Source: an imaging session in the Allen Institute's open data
# Visual cortex holds a motionless pattern for minutes, then carries its negative

The mouse in this session could not stop licking. It was learning to lick when a pattern of stripes turned by a right angle, and every premature lick postponed the turn. For half an hour it licked about every two and a half seconds, so the same motionless stripes stayed in front of it for one, two, even three minutes. By accident it ran an adaptation experiment on itself.

Neurons in its primary visual cortex (V1) kept reporting the stripes throughout. When a long-held pattern finally went, the cells that prefer its photographic negative were active for some twenty seconds, although no such pattern was on the screen. This looks like the neural form of an afterimage, and it was clearest for horizontal stripes. Meanwhile most of the population rose and fell in time with the animal's licking.

## The circuit and the task

V1 receives the retina's signals through the thalamus, mainly in layer 4, and passes them up to layers 2 and 3, which feed other cortical areas. Many of its neurons prefer edges of one orientation. Some, the simple cells, also need the light and dark parts to fall in particular places. The same neurons receive signals about movement and arousal from elsewhere in the brain.

The session followed 2,835 neurons for an hour in a 15-week-old male mouse. They lay in eight planes, each 400 µm across and imaged 9.5 times a second, from 42 to 309 µm deep. That spans layer 1, layers 2 and 3, and probably the top of layer 4. The calcium indicator, jGCaMP8s, was expressed under a gene common to all neurons, so excitatory and inhibitory cells cannot be told apart. It was tethered to ribosomes, which concentrates it in cell bodies. Activity is given as percent brightening over a cell's baseline, which for slow fading and after-effects is held fixed across the hour.

This was the first training stage in which water must be earned. A static, full-screen grating is always present and switches directly to the other orientation (Front Behav Neurosci 2020, PMC7324787). There were four gratings: two vertical and two horizontal, labelled A and B. In the published design a black–white edge sits at the centre of the screen, so A and B should be each other's negatives. That relation, and which pair is vertical, are taken from convention, because the images were not available.

In the first 33 minutes the mouse aborted 96% of 819 trials by licking early. The grating changed only 30 times, and 14 gratings lasted over a minute, the longest 195 s. Then the licking waned and changes came about every 9 s. In the last 21 minutes the mouse answered only 22 of 111 changes, but it never licked on the 24 sham trials in which nothing changed. It could use the stimulus and mostly did not.

## Each grating keeps its own cells active

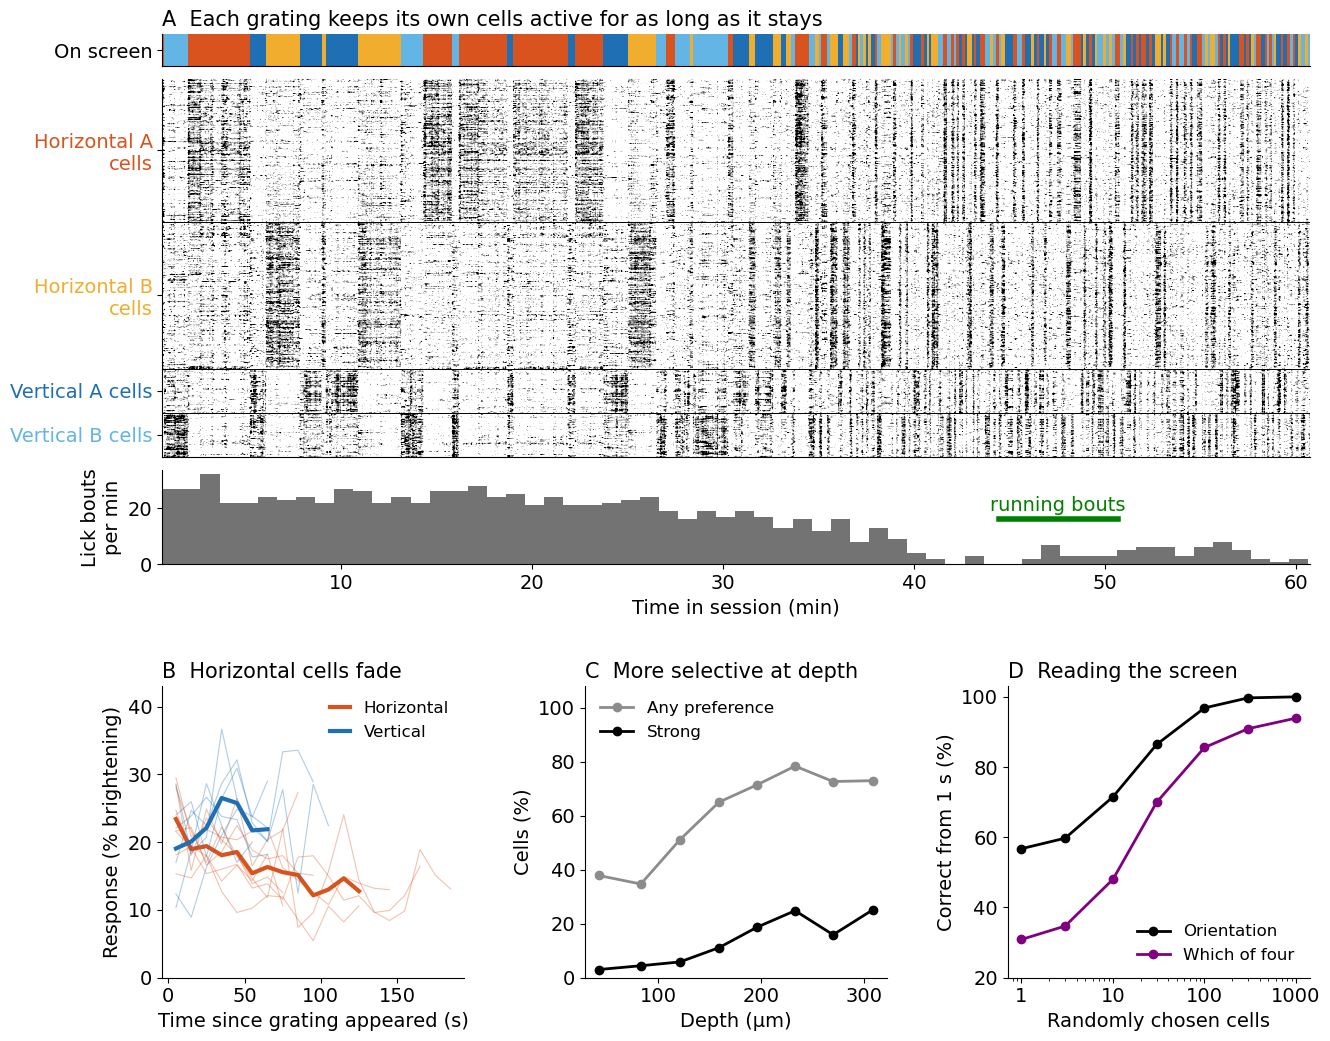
Each grating had its own set of neurons, here called an ensemble. The four ensembles in panel A, just over 500 cells in all, were identified from the brief presentations late in the session. The long early presentations are therefore an independent test of them. Dark marks show activity, and the blocks last as long as the gratings do.

In the first ten seconds the ensembles were about 21% brighter than under the other orientation. What followed depended on the stripes (panel B, one thin line per long presentation). Horizontal ensembles faded in all eight presentations, keeping on average 66% of their response at one minute. In the four longest they fell to roughly half by two minutes. Vertical ensembles showed no consistent fading, and at one minute averaged 114% of their starting response over six presentations. Even beyond the first minute, a single second of population activity identified which of the four gratings was present 97% of the time.

The signal belonged to the cell bodies: the surrounding mesh of axons and dendrites showed less than a tenth of it. Over seconds, it did not need body movement. Late in the session, after ten seconds or more without a lick or a turn of the running wheel, the selective response was still 20%, against 26% just after a movement. Whether it would last for minutes in a still animal is unknown, because during the long presentations the mouse never rested for more than five seconds.

The likely source is a thalamic input that adapts only partly, reinforced by connections among similarly tuned cortical cells. Small eye movements may also have refreshed the image. Eye position was not available, so a still screen need not mean a still retina.

## The lasting signal is sparse and stronger at depth

Between 2 and 6 s after a change, 63% of neurons showed some reliable preference among the gratings. Only 15% were strongly selective, meaning that the grating explained over a quarter of their variation from one presentation to the next. Such cells made up about 5% of neurons at 83 and 121 µm, and 15–25% between 196 and 309 µm (panel C). Superficial cells gave weaker signals overall, but the gradient remained among cells whose signals stood equally clear of the noise. Other work also finds that responsiveness nearly doubles from upper layer 2 to layer 4 (eNeuro 2020, PMC7092962). Nearness to the thalamic input is the simplest explanation.

The ensembles were steady, but their members flickered. The median neuron produced 2.8 large calcium transients a minute, and the middle 80% of neurons ranged from 0.4 to 6.6. A typical transient reached about 60% brightening and was 0.55 s wide at half height. These are probably bursts, with many single spikes going uncounted. About 3% of cells were in such an event at any moment. Even under its own grating, the median ensemble member spent only 6% of the time in one, against 0.9% under the other orientation.

A downstream neuron would therefore have to pool many inputs (panel D). From one second of activity, 30 random cells gave the orientation correctly 84% of the time and 100 cells 97%. Naming the exact grating was harder, at 68% and 85%.

## A long look leaves a negative

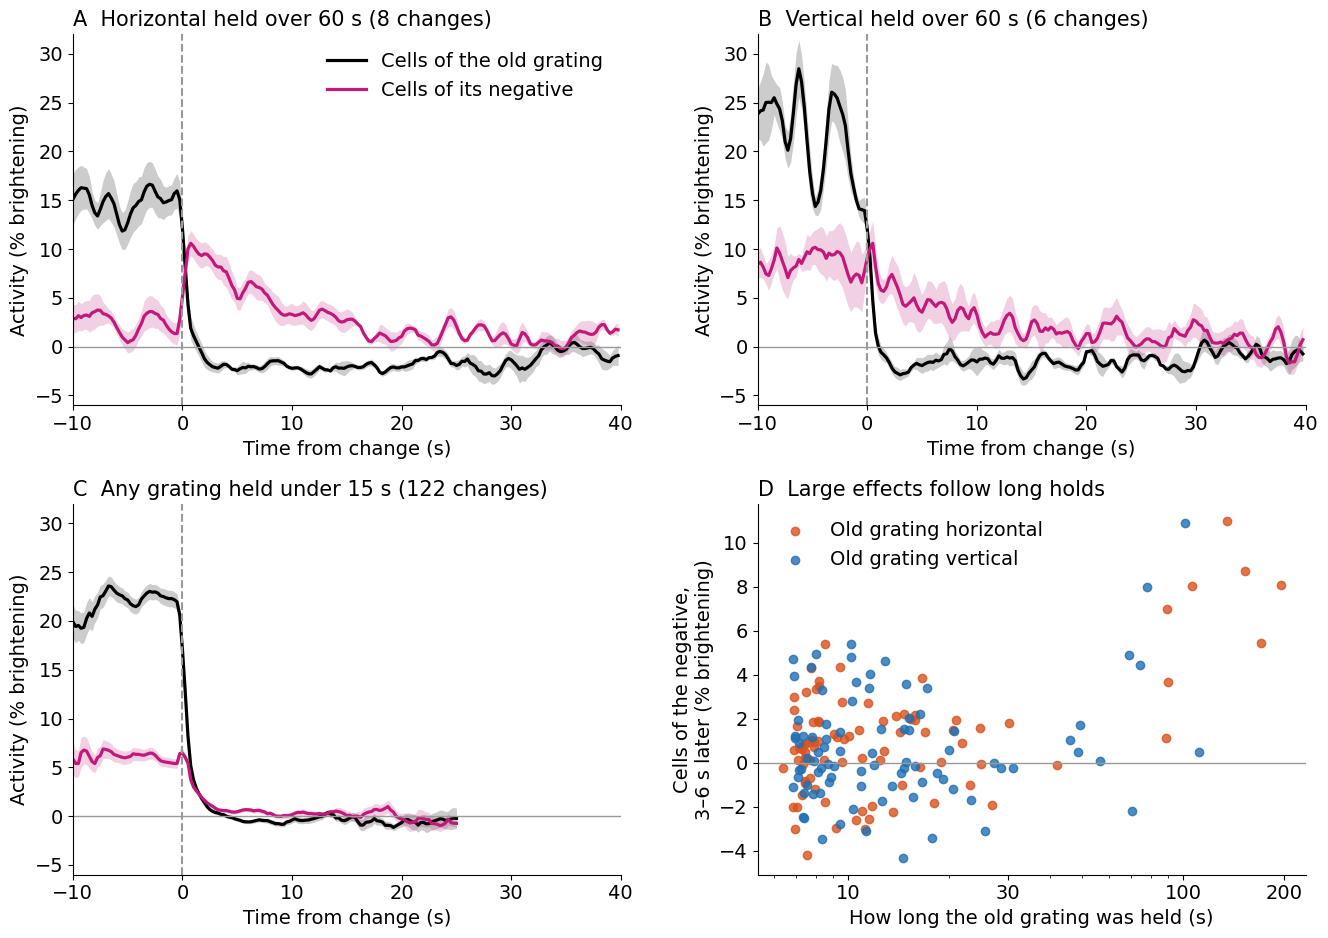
Suppose horizontal A gives way to a vertical grating. Neither horizontal ensemble now has its stimulus, and both should settle to their usual level under vertical stripes. That level is zero in the figure, which leaves out fluctuations shared by the whole population. After brief presentations they nearly did settle (panel C). After presentations longer than a minute they split apart (panels A and B).

Three to six seconds after those 14 changes, the cells of the departed grating were 2.1% below their usual level. The cells of its negative were 5.7% above theirs, which is 27% of their response to the real thing. The negative's cells exceeded the old grating's cells in all 14 cases. After the 122 presentations shorter than 15 s, the corresponding figures were −0.1% and +0.6%. The gap between the two ensembles closed with a time constant of 17 s (95% interval 14–21 s). By 20–30 s the negative's cells were only about 1% above their usual level, but a gap remained in all nine cases where the next grating lasted that long.

After horizontal stripes this was clearly new activity, and not calcium left over from the previous grating. The negative's cells climbed from 2.5% before the change to 6.6% after it. The 289 most position-specific cells, nearly all of them horizontal, ignored the negative of their own grating while it was on the screen (−0.7%). When it left after a long stay, they rose to 9.1%. The vertical case is less clear. There the negative's cells were already active, at about 8%, and on average merely subsided slowly.

All the long presentations came while the mouse was licking hard, and all ended in a reward, so its state is a rival explanation. But after 45 rewarded changes that followed brief presentations, the negative's cells reached only 1%. Within the licking period alone, the split grew with the duration of the preceding grating (rank correlation 0.56 over 30 changes), even allowing for time in the session. That relation came mainly from horizontal gratings (0.81, against 0.21 for vertical). The split also appeared in uncorrected fluorescence and in inferred firing.

The negative was nonetheless an imperfect copy. Among cells of the old orientation, the after-response correlated only about −0.3 with preference for the old grating, and in three of the 14 cases the negative's cells stayed near or below their usual level (panel D).

Fatigue of the active cortical cells would explain their dip, but would not by itself switch on the opposite ensemble. Adaptation to local brightness would explain both. Retina that has lain under a white bar becomes less sensitive than retina under a black bar. Any new image then reaches cortex with the old stripes printed on it in reverse. Human afterimages are commonly attributed to such retinal rebound, though there is evidence that cortex contributes too (Sci Rep 2017, PMC5253736). A retinal origin is a guess here, and release from inhibition between the two ensembles could also play a part. Nothing in the session shows whether the mouse saw an afterimage.

## Horizontal cells care more about stripe position than vertical cells

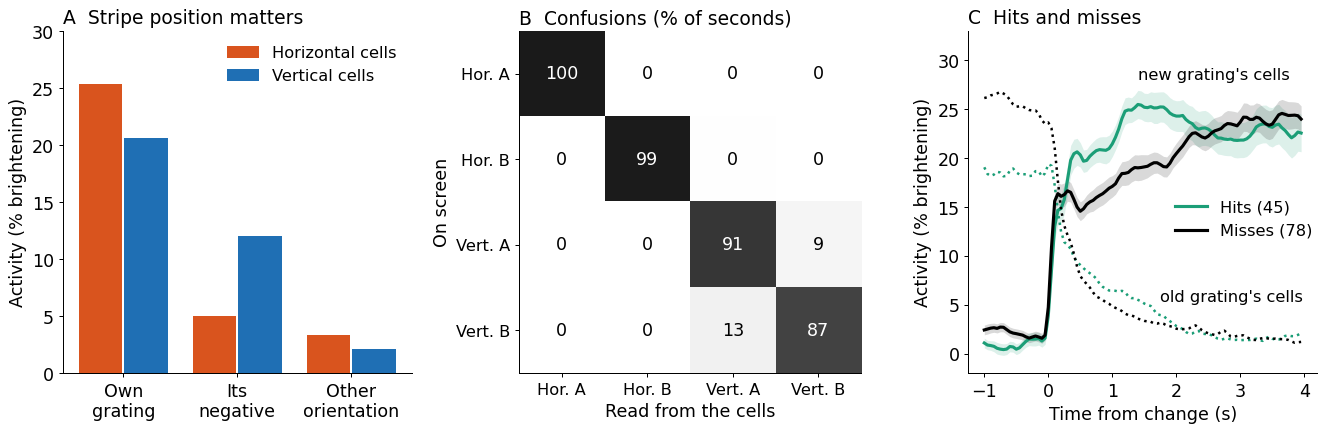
The afterimage is visible only because these neurons care where the stripes fall. For horizontal cells, the negative of the preferred grating evoked just 8% of the preferred response, measured above the level under the other orientation (panel A). For them, swapping black and white was nearly as great a change as turning the stripes. They behaved like simple cells.

Vertical cells were much less particular, giving 53% of their response to the negative. They were also scarcer, 98 strongly selective cells against 320. The population mistook one horizontal grating for the other in 2 of 1,782 seconds, but confused the vertical pair in 158 of 1,466 (panel B). These confusions came in runs of up to 8 s, as if the stripes had shifted for a while.

Perhaps they had, on the retina. Head-fixed mice move their eyes mainly sideways, in jumps of around 12°, when they try to turn their heads (Curr Biol 2020, PMC7284311). A sideways jump slides horizontal stripes along themselves and changes little, but it can put a white vertical bar where a black one was. That would blur the vertical cells' apparent preference and make fewer of them look reliable. It would also keep refreshing the vertical image, which fits its failure to fade, and smear its afterimage. That was somewhat smaller (4.4% against 6.6%), though six and eight cases are too few to establish the difference. This account is untested, and a real difference between the two groups of cells remains possible.

## Missed changes are fully registered

When the grating turned, population activity was halfway to its first peak in about 50 ms, and 24% of cells gave a reliable brief increase averaged over all changes. The first quarter second of activity revealed the change on 69 of the 70 trials that the mouse answered, some of them with a lucky early lick. It did so equally on 93 of the 95 that the mouse missed, while falsely signalling a change in 2 of 175 control moments.

Panel C compares hits and misses after the compulsive licking had eased, leaving out running. The incoming ensemble rose by 13.0 ± 1.4% on hits and 14.6 ± 1.1% on misses in that first quarter second (mean ± standard error). Hits pulled ahead only from about 0.3 s, shortly before the typical lick at 0.5 s, and the two converged again by about 2 s. Cortex was somewhat quieter just before hits (4.0% against 5.6%), but that difference was statistically marginal.

The misses were thus not failures of V1 to register the stimulus. They probably arose in circuits that decide whether water is worth a lick. The late extra activity on hits may be no more than the effect of moving, which in this mouse was large.

## Most of the population rises with each lick bout

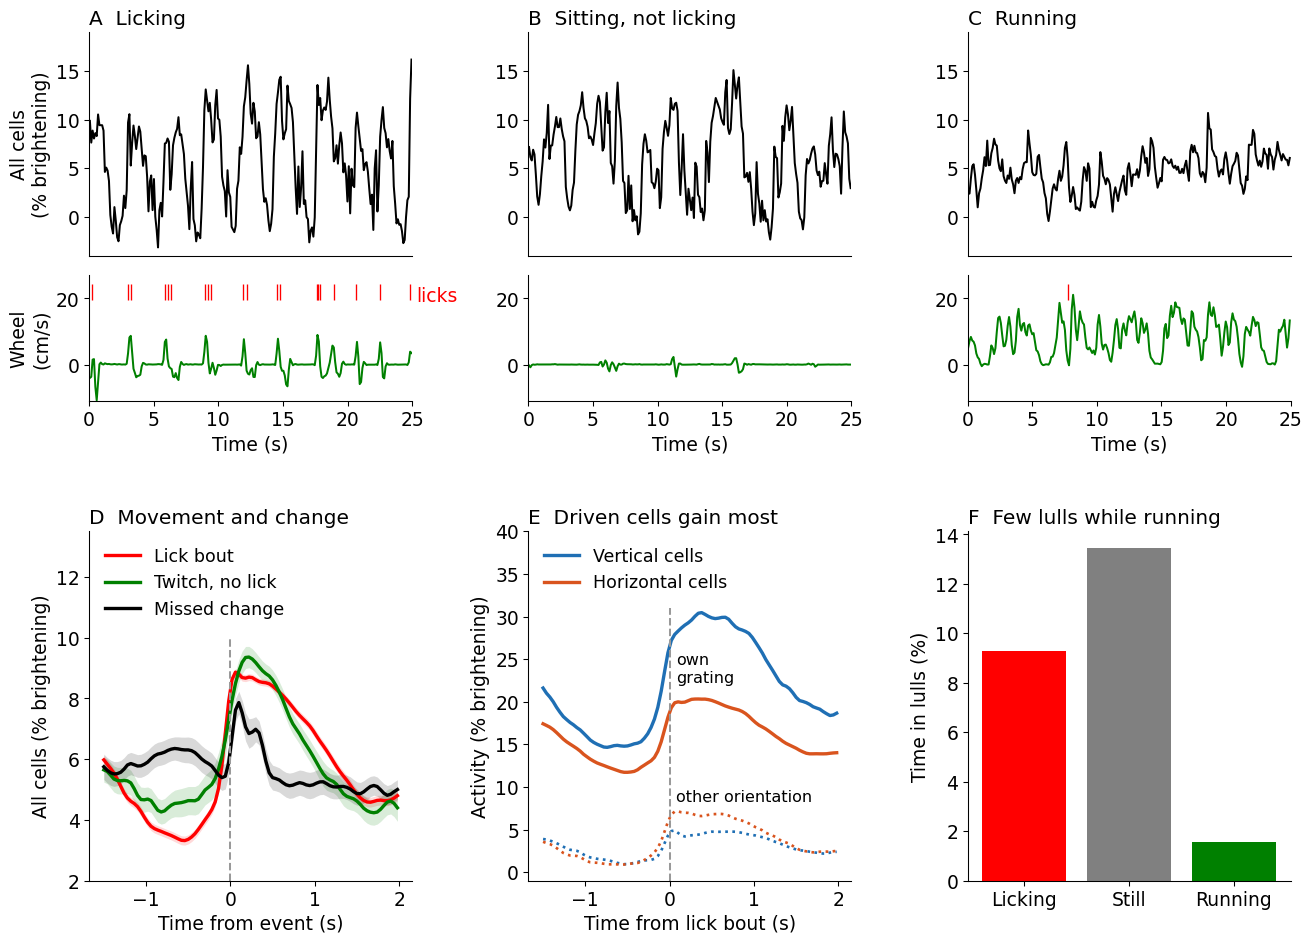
Each premature bout was a small lunge, typically two licks together with a jerk of the wheel (panel A). Across 587 bouts well away from any change or reward, mean activity climbed from 3.6% to 8.4%. Eighty percent of neurons rose and 1% fell, with at least 74% rising at every depth. Thirty random cells distinguished a bout from the pause before it 81% of the time.

By comparison, a missed change of the entire screen gave only a brief peak near 8%, and over half a second moved the population mean from 6.1% to 6.9% (panel D). A new grating mostly replaces one ensemble with another, whereas a movement lifts nearly everything. Part of this contrast comes from the starting point, because bouts began in troughs of activity.

Activity started to creep up about 0.3 s before the tongue arrived. It was half risen about 75 ms before contact, slightly ahead of the wheel. The rise did not require a lick or an aborted trial, since 71 wheel twitches without licking produced nearly as much (4.0 points against 4.7). Stray light from surrounding tissue explains only a part, as 62% of cells still rose with that signal subtracted in full.

The lift also depended on what a cell was seeing, which movement of the brain under the microscope would not readily produce. Ensembles gained 10.9 points under their own grating and 4.4 under the other orientation (panel E). The driven cells gained more in all 29 presentations that could be tested. Most of this amplification belonged to the vertical cells, whose gain was about four times larger under their own grating. For horizontal cells it was only about one and a half times larger.

Two mechanisms may combine. One is internal: some frontal axons in V1 are active with licking (Cell Rep 2022, PMC9247711), and cholinergic and noradrenergic axons track movement and arousal (eLife 2023, PMC10238096). Such inputs could explain the early rise. The other is visual, if each lunge jogs the eyes. In keeping with that, vertical cells gained twice as much under their own grating as horizontal cells did (14.3 against 7.3 points).

## Activity is steadier, but no higher, during running

The swings did not stop when the licking did (panel B). In the sitting mouse the population repeatedly dropped into lulls, moments when its pooled inferred firing fell below about a third of the usual level. Across the session these typically lasted 0.4 s. Licking may have set the timing of a fluctuation that this cortex produces anyway, or both may have followed a shared rhythm of arousal.

Late in the session the mouse ran for a total of 211 s, at about 9 cm/s. Running is well known to modulate mouse V1, usually upward (Nat Commun 2022, PMC8967903). Here it left the mean unchanged, at 5.4% against 5.5% during stillness. Instead, lulls shrank from 13% of the time to 1.6% (panels C and F). The average correlation between cells, apart from that due to the grating, halved from 0.069 to 0.034.

The horizontal ensembles' selective response grew from 21% to about 28%, while that of the vertical ensembles hardly changed. Running did not improve every readout: orientation stayed perfectly legible, but identification of the exact grating fell from 98% to 87%, entirely through confusion of the vertical pair. Sustained cholinergic activity accompanies locomotion (Nat Commun 2016, PMC5105162) and could hold the network out of its lulls. Lulls were already rare in the 20 s before the first run, so arousal may matter more than running itself. All the running fell within about six minutes, which makes this the least secure finding.

## What the session adds

In this one mouse, the upper layers of V1 carried three things at once. The identity of the active cells gave the present pattern, down to the position of its stripes. After a long look, the balance between opposite ensembles gave the previous pattern, inverted. The overall level rose and fell with the animal's movements from second to second. None of this need be a product of learning, and one session cannot say. But the animal's strategy shaped what its cortex received: by licking too often, it held the image still for long enough to leave a trace in the response to the next one.

